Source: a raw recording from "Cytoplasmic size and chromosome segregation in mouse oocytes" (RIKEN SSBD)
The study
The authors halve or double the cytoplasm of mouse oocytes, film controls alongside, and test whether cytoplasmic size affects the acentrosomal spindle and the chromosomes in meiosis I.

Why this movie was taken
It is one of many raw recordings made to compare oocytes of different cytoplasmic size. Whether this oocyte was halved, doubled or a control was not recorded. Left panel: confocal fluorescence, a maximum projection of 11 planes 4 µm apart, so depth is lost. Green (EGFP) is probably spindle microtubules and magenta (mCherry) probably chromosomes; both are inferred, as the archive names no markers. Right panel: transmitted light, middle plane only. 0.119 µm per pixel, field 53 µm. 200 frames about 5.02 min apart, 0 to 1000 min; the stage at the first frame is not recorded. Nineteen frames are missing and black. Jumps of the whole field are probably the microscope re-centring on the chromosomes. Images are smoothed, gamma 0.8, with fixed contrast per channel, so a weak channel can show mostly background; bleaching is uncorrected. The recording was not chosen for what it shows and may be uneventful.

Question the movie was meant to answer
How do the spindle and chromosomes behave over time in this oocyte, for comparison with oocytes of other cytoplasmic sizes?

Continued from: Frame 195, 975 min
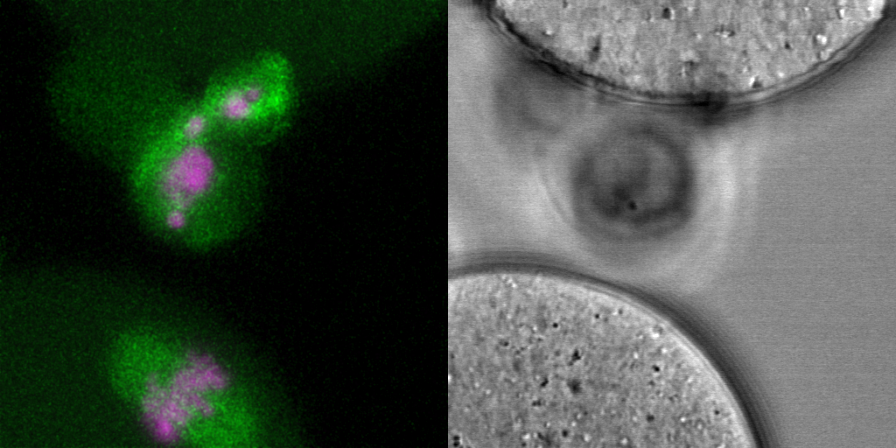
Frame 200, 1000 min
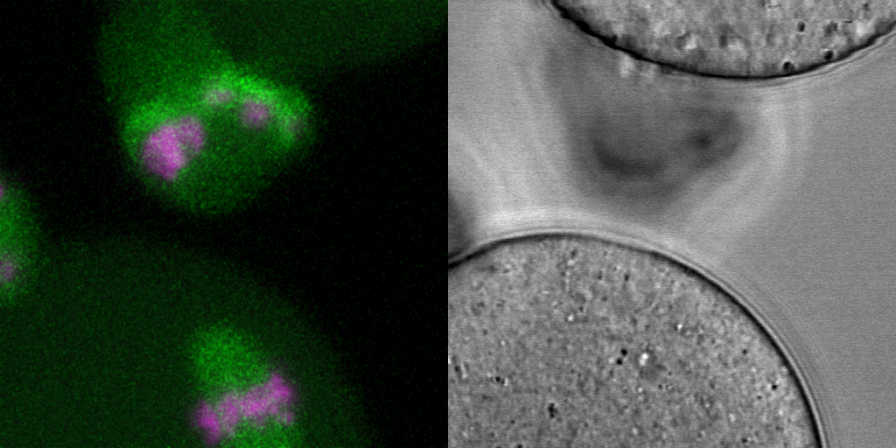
The lower oocyte holds its chromosomes in a metaphase-like plate, while the polar-body remnant still has no bipolar spindle as recording ends. The plate already looks narrow at 980 min, then broader and narrow again, so much of the unevenness I saw at 975 min was probably tilt. By 1000 min the plate is about 12 µm wide and sits across the spindle, whose axis has turned by roughly 25–30°. No segregation is visible, consistent with metaphase II arrest, normally maintained by Emi2 (PMC11811201).

In the polar-body cell, the chromatin satellite rejoins the main mass by 995–1000 min, weakening my suggestion of progressive loosening. Microtubules form a continuous arc from the mass, past the intermediate chromosome, into the small body. Between 990 and 995 min the cleft between the bodies fills in fluorescence, but the small body's microtubule signal hardly falls. A second refusion that mixed their cytoplasm would be expected to dilute or dismantle that array, so rolling and defocus explain the closing cleft at least as well.

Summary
Oocyte meiosis I depends on CDK1-driven nuclear envelope breakdown, followed by acentrosomal spindle assembly and pulling on bivalents held together by cohesin. These mechanisms come from other work. The original oocyte has an intact germinal vesicle at 0 min. Its chromatin is condensing by 20 min, and nucleus and nucleolus are gone by 25 min. Microtubules form a compact ball at 50–65 min, are dense and elongated by 85 min, and form a bipolar spindle about 28 µm long by 166 min. Most bivalents form a loose band by 191 min; the last clear off-equator one joins by 392 min, and a plate is present by 447 min. The plate is intact at 457 min, the chromatin in view has halved and moved outward by 462 min, and a polar body is being pinched off at 482 min.

The recording then follows a neighbour's probable polar body. From 583 to 653 min it elongates and cleaves without a preceding plate, leaving chromosomes in the bridge. It partly refuses by 779 min, and microtubules reappear around its compact chromosomes by 879–894 min, without bipolarity. At 1000 min an oocyte below, probably the original, holds a metaphase II-like plate.

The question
The movie answers this partly. It shows envelope breakdown (20–25 min), spindle assembly (50–166 min), gradual alignment (191–447 min) and anaphase I onset (457–462 min), roughly 435 min after breakdown. Alignment is slow, with stragglers, but ends in a plate (447–457 min). Equal segregation cannot be judged, because the inner chromosome set leaves view. The oocyte can be followed continuously through anaphase; later frames mostly show other cells. Its size class is unrecorded, but its rounded outline fits a circle about 60 µm across, against the usual 70–80 µm (PMC4728387) and about 53, 58 and 66 µm in three other recordings of unknown class. This suggests reduced cytoplasm without proving it, since the arc is partial. One movie alone cannot show any effect of cytoplasmic size. Spindle lengths are also projections, affected by tilt.

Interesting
1. The probable polar body cleaves without a plate, then partly refuses (583–779 min). Chromatin in the bridge may have blocked abscission. Cleavage is clear; refusion is likely and its cause uncertain. Membrane and midbody markers, Aurora B inhibition, or laser removal of the trapped chromatin could test this.

2. Its compartments behave differently: one compacts its chromosomes and loses microtubules by 739 min while the other keeps a dense array, then microtubules return on the bridge side and spread around the mass (859–894 min). M-phase cytoplasm may have leaked across. I am fairly sure of the regrowth, as the signal around the mass rises over threefold and persists, and less sure of the leak, since projection overlap could contribute on the bridge side. A CDK1 activity sensor plus photoactivated cytoplasmic dye, or cutting the bridge, would test it.

3. The polar body's chromosomes never form a plate, whereas the oocyte's do by 980–1000 min. Small volume or missing pole organisers and checkpoint control could explain this. The contrast is clear, the cause a guess. Pole and kinetochore markers, or injecting oocyte cytoplasm into polar bodies, could separate these.

